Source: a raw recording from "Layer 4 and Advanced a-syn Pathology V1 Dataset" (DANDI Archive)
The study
Alpha-synuclein preformed fibrils (PFFs), which seed Lewy-like aggregates, were injected into mouse primary visual cortex (V1). Neuronal calcium was imaged there in vivo to follow activity in layer 4 (3-6 months after injection) and, in other mice, at an advanced stage of pathology. The files do not say whether a given mouse got fibrils or was a control.

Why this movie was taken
It is a spontaneous activity run in a live Scnn1a-Cre:GCaMP8s mouse, 4 months after injection. Two-photon imaging of GCaMP8s, targeted mainly to layer 4 excitatory neurons; it brightens when they fire and does not label aggregates. Left: fluorescence, fixed contrast. Right: same field, dF/F above each pixel's 30th percentile in this clip, 0% (black) to +61% (white); fine speckle is noise, embossed edges are tissue motion. Excerpt of raw frames 1264-1863 of 3000, acquired at 10 Hz, 4 averaged per frame: 150 frames, 0.4 s apart, 0 to 59.6 s. Brief events are blurred by averaging. Frames rigidly aligned and smoothed; bleaching not corrected. Scale not recorded; the view may be rotated or mirrored.

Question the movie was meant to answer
What spontaneous calcium activity, if any, do the labelled V1 neurons show during this minute, where, when, and how coordinated is it?

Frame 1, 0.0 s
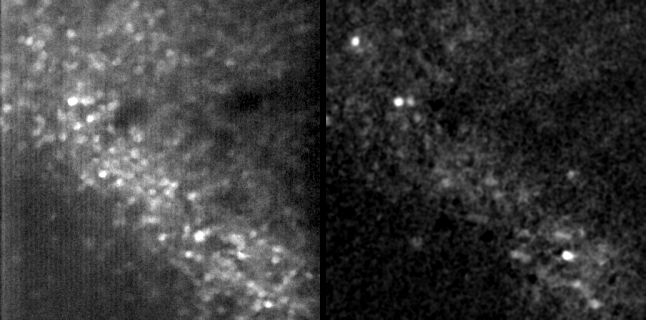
Excitatory neurons of primary visual cortex, mostly in layer 4, fill this field with GCaMP8s, a cytosolic sensor that brightens when spikes open voltage-gated channels and calcium enters the soma. In V1 these cells normally receive thalamic input, excite one another locally and pass activity on to layer 2/3, while inhibitory interneurons, not targeted here, restrain them. Without a set stimulus, firing reflects ongoing thalamic and cortical drive and the animal's arousal. The run asks how much of this activity remains and how coordinated it is four months after injection, though nothing here tells us whether this mouse received fibrils.

The labelled somata crowd into an oblique band, probably where a tilted or curved layer 4 crosses the optical plane; sparser cells and diffuse neuropil lie on one flank and little label on the other. Dark gaps among them are probably blood vessels.

At this moment firing looks sparse. Three cells stand well above their own baselines: one in the sparse group beyond the band, one in the band's nearer end beside a weaker neighbour, and one in its far end. Several cells around that last one are mildly raised, but most bright somata show little dF/F, so their brightness reflects resting fluorescence or expression. One frame cannot show whether these signals are rising or decaying.

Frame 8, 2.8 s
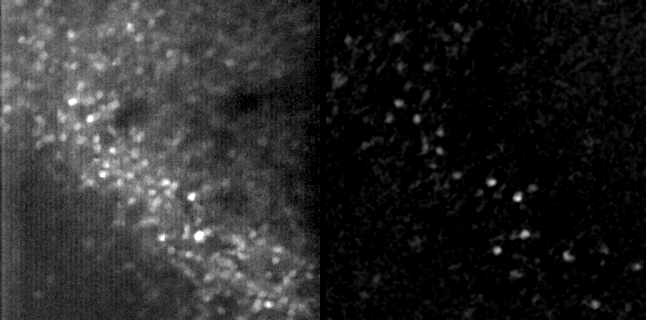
Layer 4 goes through a broad but loose bout of firing, with different neurons joining over about two seconds instead of spiking together. The number of clearly raised cells grows from about seven at 0.0 s to more than twenty at 2.0 s. The cell in the sparse group was already decaying and has gone by about 1.2 s, while several cells at the band's near end rose. By 1.2-1.6 s two neighbours further along the band and another toward its far end were strongly raised, and by 2.0-2.4 s more mid-band cells had joined. Most of these are now fading, though several remain above baseline.

The far-end neuron stayed bright from the start until it began to dim after 2.4 s, probably because repeated spikes kept refilling its calcium; a single GCaMP8s transient usually decays faster. The staggered onsets suggest shared but weak drive, from thalamus or local excitation, with inhibition perhaps limiting recruitment. Diffuse signal peaked at 1.6 s, about 16-21% above baseline in labelled tissue but 6% where label is scarce, and is now at baseline. That fits a shared neuropil input, with the poorly labelled flank collecting only stray light. The tissue also shifted slightly around 1.2 s, so movement may have accompanied the bout, and a small focus change could contribute.

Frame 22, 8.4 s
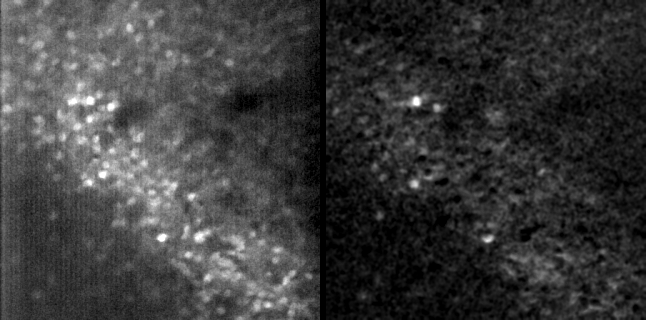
The loose bout breaks up into scattered, brief firing, then diffuse signal rises across the labelled tissue. Cells toward the far end were still raised at 3.6 s, and one fired strongly there at 4.8 s as most mid-band cells decayed. By 5.6-6.4 s activity had moved to a few neurons in the near end and the sparse group, and a neuron beyond the band fired from 6.0 to 7.2 s. Each place was served by different cells, so this looks more like independent recruitment than a travelling wave.

One lower-band neuron jumped within 0.4 s at 7.2 s, when the field was otherwise quiet, and has since fallen to about half. Now a near-end neuron is newly bright, while a cell at the band's edge strengthens after weak signalling since 4.8 s.

The diffuse rise is about 11-14% over band and far neuropil but 4% where label is scarce, as expected if many axons and dendrites receive shared input without most somata firing. The cells have shifted by a small fraction of a soma, which explains the dark edges beside them but hardly a rise this broad; a focus change remains possible, and arousal or movement could cause both.

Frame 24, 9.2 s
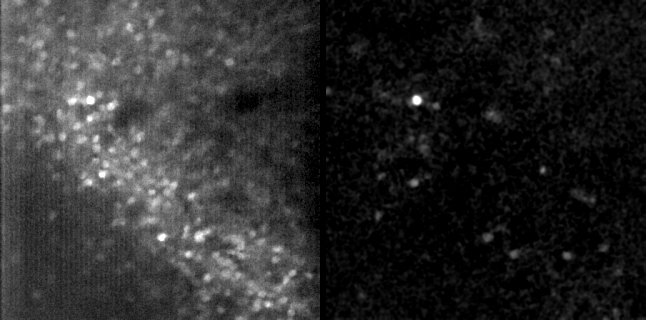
The diffuse rise ends within 0.8 s, leaving a handful of independently active neurons. It fades across band and neuropil together, roughly halving by 8.8 s. The dark edges beside cells vanish as the tissue returns to its usual position, so displacement produced those edges, but the shift is too small to explain a rise spread through neuropil. A brief shared input to axons and dendrites fits better, since GCaMP8s can follow a decay this quick (half-decay near 0.2 s in fly visual neurons, PMC10060165); a focus change is not excluded.

The near-end neuron, by contrast, stays intensely bright through all three frames while its neighbour fades, so it probably keeps firing, with new spikes replacing the calcium that pumps and buffers remove. The lower-band cell dims slowly. Its crescent shape at 8.4 s came from motion, but the transient itself is real, having begun over a second earlier in still tissue. Two or three far-end cells and one small source beyond the band are now weakly raised. Their low, scattered signals suggest sparse spiking, without a coordinated population burst.

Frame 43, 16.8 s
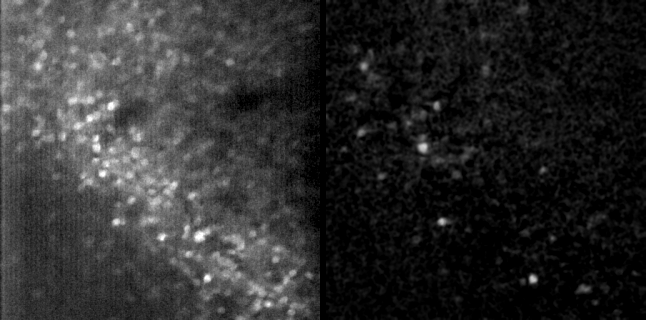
Layer 4 keeps firing sparsely, with the active set turning over cell by cell. The intensely bright near-end neuron declines from 10.4 s and is at baseline by 12.8 s, as expected when its spiking stops and calcium is cleared. Its neighbour stays modestly raised, so the two are not locked together. A cell outside the band peaks around 10.0-11.6 s, then fades.

Diffuse signal rises twice, at 10.0-10.4 s and again at 11.6 s, dropping to baseline within 0.4-0.8 s each time. Both rises reach about 10% over band and neuropil, against 4-5% where label is scarce, and come with almost no displacement, which favours brief shared input to axons and dendrites, though focus shifts remain possible. Few somata join the first; at 11.6 s a few new cells start, one of them at the far end. Soma firing is then very sparse at 12.4-12.8 s.

By 14.4 s, adjacent upper-band neurons are active together. They dim by 15.6 s, then only one rebrightens, so any shared drive gives way to separate firing. Two touching cells at the band's edge diverge similarly. The far-end neuron stays raised from 11.6 s and strengthens by 16.8 s, probably through repeated spiking.

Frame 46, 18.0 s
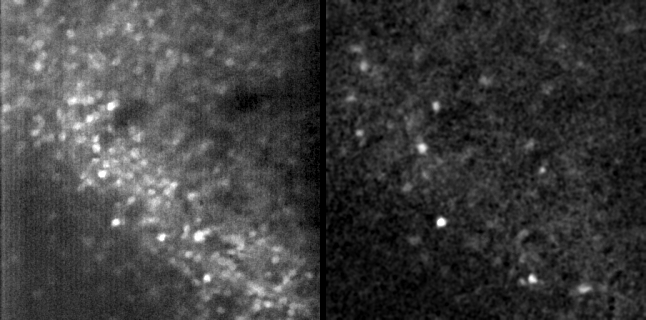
A few layer 4 neurons keep firing through a lull in the surrounding neuropil, then diffuse signal jumps across the field. Between 16.8 and 17.6 s background dF/F falls to a minimum, yet the far-end neuron, the upper-band neuron and several weaker near-end cells stay raised. Their activity therefore doesn't depend on a field-wide rise. The upper-band neuron peaks near 17.2 s and then eases.

One of the touching cells at the band's edge strengthens from 17.6 s, before the diffuse rise, and is the brightest source by 18.0 s. Its partner's weak signal fades, so probably only one is accumulating calcium from repeated spikes.

The diffuse rise appears within 0.4 s and is weakest where label is scarce, consistent with a new shared input to axons and dendrites. It recruits few somata strongly. Small gains in other cells, including one beyond the band, could partly reflect this added background, and slight movement or a focus shift remains possible.

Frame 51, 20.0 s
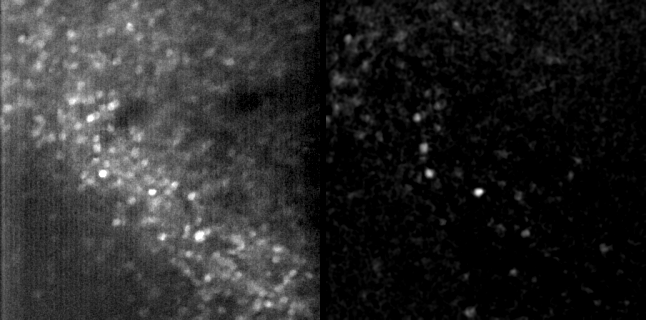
Firing in layer 4 passes to a new set of neurons while earlier participants fall silent. The edge neuron that was brightest at 18.0 s holds at 18.4 s, then decays to near baseline by 19.6 s as calcium clearance outpaces new entry. Two band neurons begin rising at 18.4 s and are intense by 18.8 s; a third, nearer the upper end, joins at 19.2 s along with several weaker cells. One cell beyond the band appears only briefly. The upper-band neuron stays raised throughout but dims. These overlapping yet staggered transients suggest loose shared excitation, with each cell following its own spike train.

Diffuse signal dips at 18.4 s, then stays raised from 18.8 to 19.6 s. It is patchy: at 19.2 s it reaches about 16% around the sparse group but 6% at the far end, so a uniform change of brightness cannot account for it, and regional neuropil input probably does. Embossed edges and stretched somata at 19.6 s show some displacement as well. By 20.0 s the rise has collapsed within 0.4 s, as quickly as GCaMP8s can decay. Four band neurons remain visibly active, the mid-band one strongest.

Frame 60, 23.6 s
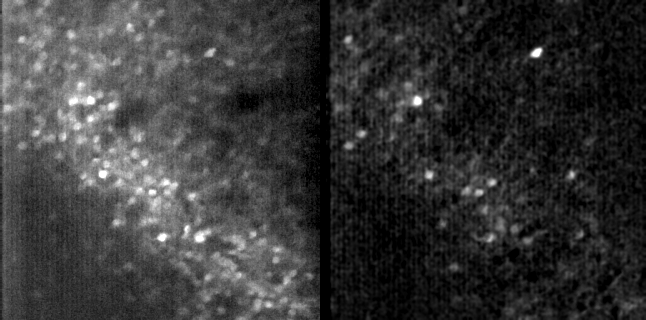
Layer 4 renews its active set again, with prolonged firing in some neurons and brief bouts in others. Two of the four active band neurons fade by 20.8-21.2 s; the other two persist, and the mid-band cell dims slowly, probably as its spiking slackens. At 21.6 s several neurons at separate sites then jump together: the mid-band cell's immediate neighbour, a near-end neuron, a far-end neuron and a cell beyond the band. This near-coincidence suggests a brief drive shared across the field.

They then part ways. The neighbour and the near-end neuron stay intense from 22.0 s, consistent with sustained spiking; the far-end neuron declines; and the cell beyond the band largely decays, then brightens again by 23.6 s, probably two spike bursts. A third cell beside the mid-band pair is raised by 23.6 s.

Diffuse signal is minimal at 20.8 and 22.4 s, and higher at 21.6 and 23.2-23.6 s, when the tissue is slightly displaced. Here motion cannot be separated from neuropil input, but the near-end and mid-band neurons stay bright in the settled tissue at 22.4 s, supporting genuine firing.

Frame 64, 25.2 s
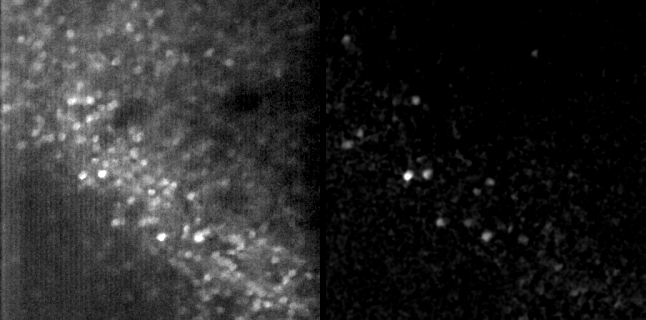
Calcium clearance dominates in layer 4 as the last active set winds down, while a few neurons fire strongly against that trend. The cell beyond the band stays bright until 24.0 s, then fades to a trace by 25.2 s. The near-end neuron dims over the same period, so its long bout of spiking has probably slackened. The three adjacent mid-band cells fade, one being lost by about 24.8 s.

A lower-band neuron jumps within 0.4 s at 24.0 s, probably through a spike burst, then decays over the next second. Two close neighbours at the band's edge show staggered firing. One peaks at 24.0-24.4 s and eases; the other, only weakly raised until 24.8 s, jumps within 0.4 s to become the brightest source, again probably a burst. Their peaks differ by about a second, so any input they share does not lock them together. One of the touching pair further along the edge also rises modestly.

The diffuse signal falls to baseline by 24.0 s just as the tissue settles, so here a fading neuropil input and the end of displacement cannot be told apart.

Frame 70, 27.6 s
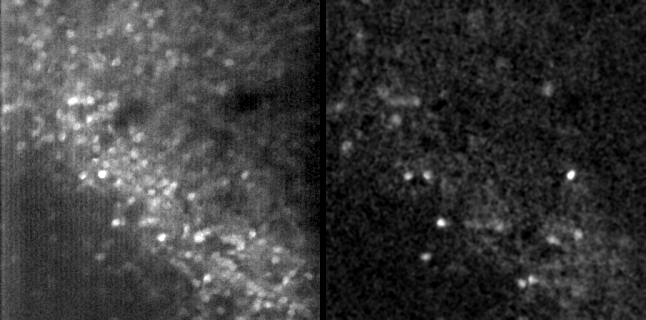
Layer 4 passes from a lull into a new recruitment phase, with activity spreading to its far end. By 26.0 s the mid-band trio is almost silent and diffuse signal is minimal, yet the edge neuron is still intense and one of the touching pair has strengthened sharply since 25.6 s, while its partner stays weak. Both therefore fire without a field-wide rise. A small cell on the poorly labelled flank, visible from 26.0 s, brightens slowly.

Diffuse signal then climbs from 26.4 s, first patchily in the mid-band and then at the far end, reaching 10-14% there while it stays at 5% where label is scarce. This gradual, regional build fits growing input to axons and dendrites better than the earlier abrupt jumps did, although stretched signals at 27.6 s suggest slight displacement adds to it.

A neuron beyond the band, faint at 26.4 s, steps up by 26.8 s and again at 27.6 s, probably through successive spike bursts. Two adjacent far-end cells brighten together at 27.6 s as two others nearby strengthen, suggesting shared drive. Meanwhile the edge neuron dims as its close neighbour recovers, so those two remain only loosely coupled.

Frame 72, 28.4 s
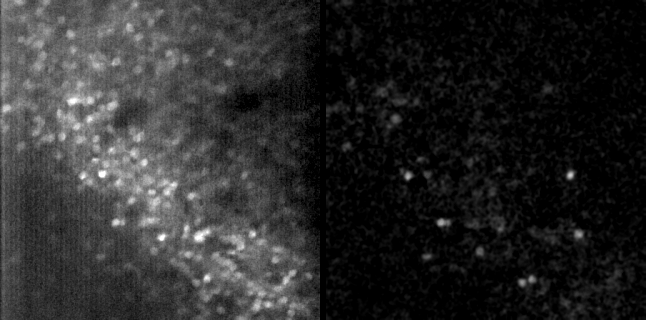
Recruitment stalls: calcium clearance now outpaces entry in most of the active layer 4 neurons, though a few cells hold or join. The two adjacent far-end cells stay bright together at 28.0 s and ease in parallel by 28.4 s, after the diffuse rise has gone, so their joint activity is probably genuine and may be locally shared. The two others nearby diverge, one fading into the background while the other holds.

The cell beyond the band decays steadily, as does the small cell on the poorly labelled flank. The brighter of the touching pair dims too, as its partner rises beside it at 28.0 s. Of the two close neighbours at the band's edge, one drops to a trace while the other persists. Another cell along the band first stands out at 28.4 s, probably from fresh spiking.

Diffuse signal collapses within 0.4 s. The fall is about 7-10% in labelled tissue and 3% where label is scarce, with no clear shift of the tissue. GCaMP8s in axons and dendrites can decay this fast, so shared neuropil input remains the likelier source of the preceding rise, although a focus change is not excluded.

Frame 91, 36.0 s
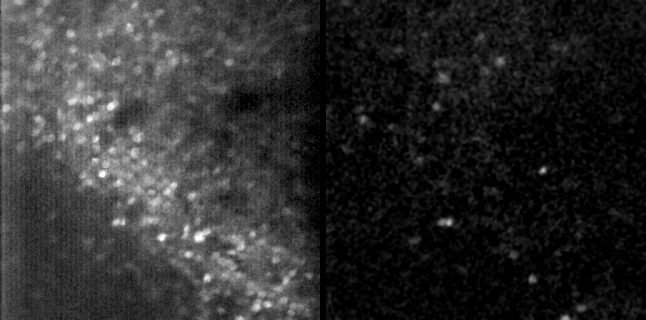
Layer 4 winds down to near silence, then restarts with different neurons while a few cells keep firing throughout. The far-end neighbours remain bright together until 30.8 s, but by 33.6 s one is lost and the other has rebrightened, so their shared drive did not last. Two touching neurons at the band's edge stay raised throughout, although their relative brightness changes. Beyond the band, one neuron fades as another appears by 30.8 s and persists to 36.0 s. Such long signals suggest repeated spiking, though slow focus drift could contribute.

The lull is deepest around 31.6-32.0 s, when only three to five cells stand out. A small diffuse rise at 32.8-33.2 s ends it: a near-end neuron rises at 33.2 s and is intense by 33.6 s, after the diffuse signal has gone, so input shared with the neuropil may have started its firing without being needed to sustain it. An immediate neighbour joins at 34.8 s, then fades as the first dims. An upper-band neuron also joins.

Diffuse signal peaks again at 35.2 s, by about 9-10% across labelled tissue, in almost motionless tissue, which fits a brief shared neuropil input. By 36.0 s little of it is left, but several sparse-group cells are modestly raised.

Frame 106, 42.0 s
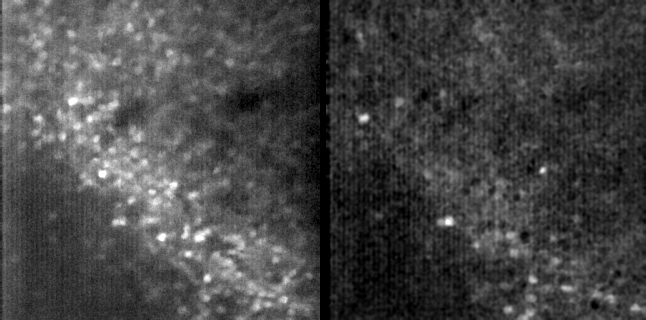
Layer 4 keeps a small, persistent set of neurons firing through quiet troughs, while diffuse rises come and go and the largest ends the interval. The sparse-group cells, still raised at 36.8 s, are almost silent by 38.0 s, so their joint activity was brief. A cell at the band's end nearest them, the touching edge pair and the neuron beyond the band all persist when diffuse signal is minimal at 38.0 and 40.8 s, consistent with repeated spiking independent of the background. One member of the pair leads at 37.2-37.6 s; the other then jumps within 0.4 s at 38.0 s, and dominance swaps again later, suggesting separate spike trains on perhaps shared drive.

Toward the far end, one neuron brightens by 36.8 s, peaks around 38.4-38.8 s and eases, while another weakens and rebrightens at 40.0 s. Two adjacent patches join only briefly.

Diffuse signal recurs at about 37, 38.5 and 39.6-40.0 s, then climbs highest at 42.0 s, about 17-21% over mid-band, far end and neuropil but 7% where label is scarce. That pattern fits strong neuropil input. Embossed texture at 41.6 s shows the tissue also moved, perhaps because the animal did, so a focus change may add to it; the pair's latest swap is uncertain.

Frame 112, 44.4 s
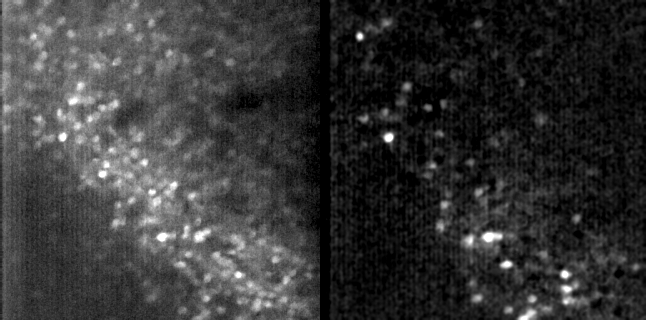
Layer 4 replaces its active set within about two seconds and recruits far more neurons than in the preceding lulls, clearly raised cells going from about 12 at 42.4 s to 28 at 44.4 s. The touching edge pair, active for several seconds, falls to a trace by 42.8-43.6 s, and the neuron beyond the band fades too, so calcium clearance now outpaces entry in both.

A lower-band neuron starts rising at 42.4 s and is intense by 43.2 s, probably through accumulating spikes. A nearby cell appears abruptly at 43.6 s, and another immediate neighbour only at 44.4 s. Toward the far end, one of two adjacent cells is bright first, at 42.4 s; as it dips at 43.2 s its partner jumps, and both are raised by 44.0 s. A near-end neuron is strong from 43.2 s and a sparse-group cell, raised since 42.4 s, strengthens. A mid-band cell jumps at 42.8 s and stays raised at a lower level, whereas one beyond the band fires only at 42.8-43.6 s.

This recruitment across distant sites suggests shared drive, with local staggering. The tissue moves, and even silent cells look most altered, around 43.6-44.0 s, so a focus shift probably brings some cells in or out. The brightest neurons outlast it in the darker, settled field at 44.4 s, which supports genuine firing.

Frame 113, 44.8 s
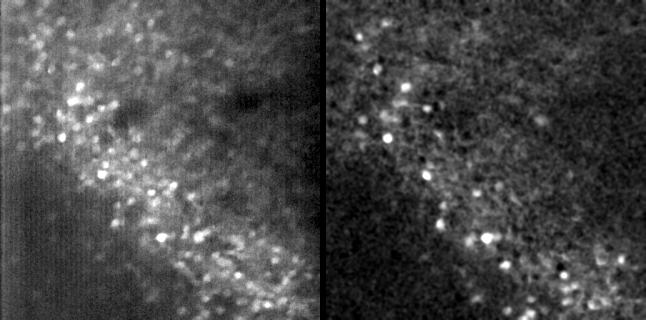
Two neurons at the band's edge probably fire fresh spike bursts, each roughly doubling or tripling its signal within 0.4 s. One is the brightly labelled edge neuron, which had only weak signal since 43.2 s. The other is a member of the touching pair, which had decayed to a trace by 44.0 s and was already rising at 44.4 s; its partner stays silent. That cell can therefore be recruited again within about two seconds of falling quiet, without its immediate neighbour. Two already raised near-end cells strengthen too.

The newly active set otherwise largely persists. The near-end and lower-band neurons remain intense, probably because repeated spikes keep replenishing calcium, whereas the bright sparse-group cell and the two adjacent far-end cells dim.

Diffuse signal jumps to one of its highest levels, about 17-21% over band and neuropil against 6% where label is scarce, as expected of shared input to axons and dendrites. Dark spots now flank several somata, however, so displacement or a focus shift probably contributes. It also makes the apparent appearance of another sparse-group cell and small far-end gains uncertain; the edge neurons' much larger jumps are more likely genuine firing.

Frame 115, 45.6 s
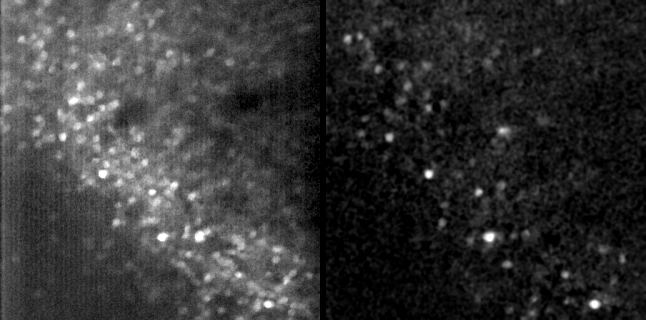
Most of the recently recruited layer 4 neurons now clear calcium faster than it enters, while firing passes to two cells at distant sites. The near-end neuron, a cell along the band's lower edge and two neurons toward the far end all dim over 0.8 s, and so does the touching-pair member that had just fired, falling to about half. The lower-band neuron stays intense, probably through continued spiking. So does the brightly labelled edge neuron; its persistence as diffuse signal falls supports a genuine burst at 44.8 s rather than displacement.

Against this decline, another far-end neuron jumps by 45.2 s and stays bright, and a neuron beyond the band appears at 45.2 s and strengthens by 45.6 s. Two neighbouring sparse-group cells are modestly raised together. These small, separated gains suggest independent recruitment more than a new population burst.

Diffuse signal drops over 0.8 s from about 20% to 6-9% above baseline in labelled tissue as most dark spots vanish, consistent with shared neuropil input waning as the tissue settles. A faint streak beside the lower-band neuron at 45.2 s might be an active dendrite, but motion could also produce it.

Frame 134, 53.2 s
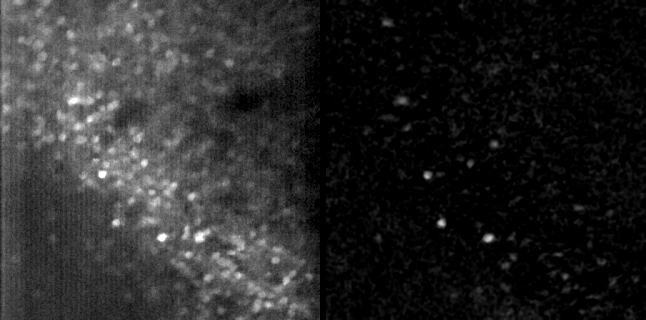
Firing in layer 4 moves from the edge of the band to two adjacent neurons beside a probable vessel, then returns to cells that had fallen silent. The edge, far-end and lower-band neurons all dim by 46.8 s as calcium clearance outpaces entry. Meanwhile the vessel-side pair becomes active, one cell intense for about three seconds through 49.6 s and its neighbour weaker. The first is fading by 50.8 s while the second holds, and both are weak by 52.0 s, suggesting separate spike trains on possibly shared input. The neuron beyond the band stays raised until 49.6 s, probably through repeated spiking, then disappears.

Diffuse signal jumps at 50.8 s across the field, about 10-16% in labelled tissue and most at the far end, in nearly still tissue, and is gone by 51.6 s. Brief neuropil input fits this, and several neurons start with it. The lower-band neuron, silent since 49.6 s, begins rising at 50.8 s and is intense by 51.2 s; a far-end cell and another just below the lower-band neuron fire as well.

The edge neuron then jumps within 0.4 s at 52.4 s and one of the touching pair follows by 52.8 s. All three remain bright against a dark background at 53.2 s, so they probably fire anew after several seconds of quiet, within an otherwise sparse network.

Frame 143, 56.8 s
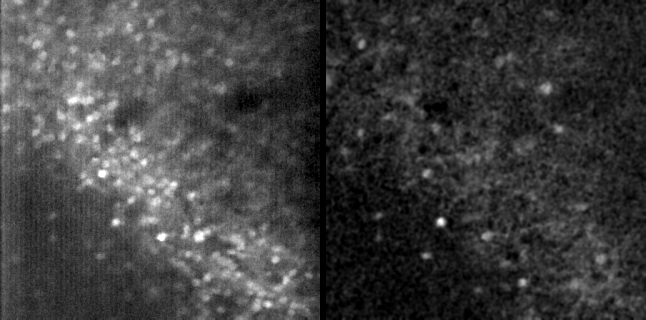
Layer 4 stays sparsely active, with long-lasting signals in a few neurons and short recruitments elsewhere, before diffuse signal rises again. The lower-band neuron holds until 54.0 s, then dims steadily to a trace by 56.4 s, as expected when spiking slackens and calcium is cleared. A cell just below it fires briefly, jumping at 54.8 s and fading within about 1.5 s. The edge neuron dips, rebrightens at 55.2 s as a close neighbour appears beside it, then eases, probably a fresh burst. The touching-pair cell below it also dips at 53.6 s but recovers and is the brightest source by 56.8 s while its partner stays silent, so these cells follow separate spike trains.

A near-end neuron and one beyond the band both stand out at 55.2 s and fade by 56.0 s, suggesting brief shared drive or coincidence.

At 56.8 s diffuse signal jumps to about 12-15% over band and neuropil, 5% where label is scarce, as another cell beyond the band and one toward the far end appear. Shared input fits this best; new dark patches beside a probable vessel and lower-band somata show slight displacement too, so a focus shift may contribute.

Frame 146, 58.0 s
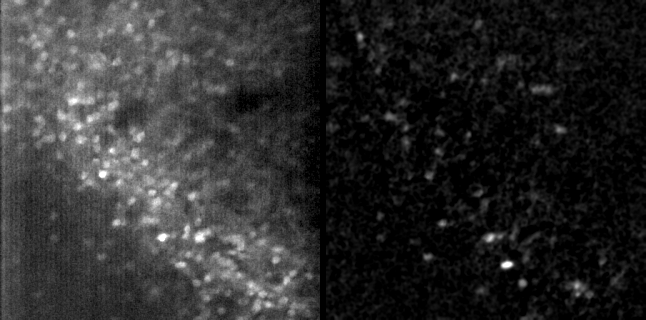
Firing in layer 4 passes along the band's edge from one neuron to others over about a second. The cell that was brightest at 56.8 s holds until 57.2 s, then falls to about half by 58.0 s as calcium clearance outpaces entry. Further along, one neuron jumps within 0.4 s at 57.2 s and then eases, while a cell just below it climbs more slowly and stays intense from 57.6 s, probably through accumulating spikes. A third neighbour, already raised, peaks around 57.2-57.6 s and dims. Their overlapping but separate time courses could reflect a common drive, though they do not fire in lockstep.

Diffuse signal, still high at 57.2 s, falls in two steps to near baseline by 58.0 s, from about 11-16% in labelled tissue and 6% where label is scarce. The new firing starts while it is high, which fits a shared input reaching both neuropil and a few somata, though a focus change may contribute. The slowly climbing cell stays bright through the fall, supporting genuine firing, although elongated somata and an adjacent dark spot suggest residual displacement distorts its size. A neuron beyond the band brightens briefly at 57.2 s, then fades.

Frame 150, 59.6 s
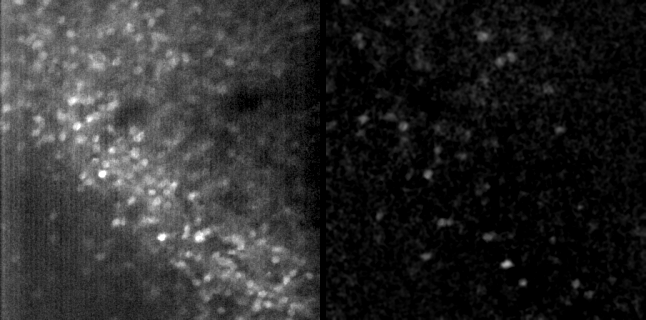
Layer 4 ends the minute winding down along the band's edge, while weak firing probably resumes elsewhere. The intense edge neuron loses signal over about 0.8 s, then nearly levels off, so clearance first outpaces calcium entry and a few further spikes probably slow the fall. Its neighbour further along the edge also eases. A cell just below dims by 58.8 s and brightens briefly at 59.2 s, when diffuse signal rises and a dark spot suggests displacement, so that gain is uncertain. By 59.6 s much of that rise has gone, yet a mid-band neuron, two near-end neurons and a few sparse-group cells remain modestly raised, favouring some genuine, scattered spiking.

Over the minute, spontaneous activity was sparse, with changing active sets and two wider but still partial recruitments. Neighbours a few cell widths apart were no more correlated than distant cells. Diffuse rises recurred every two seconds or so and tracked tissue shift only weakly; outside the two wide recruitments, somata started firing about twice as often during a rise and just after as on average. That makes shared input to neuropil and a few somata likely, with focus changes still possible. Without a known treatment or comparison, none of this can be attributed to alpha-synuclein.

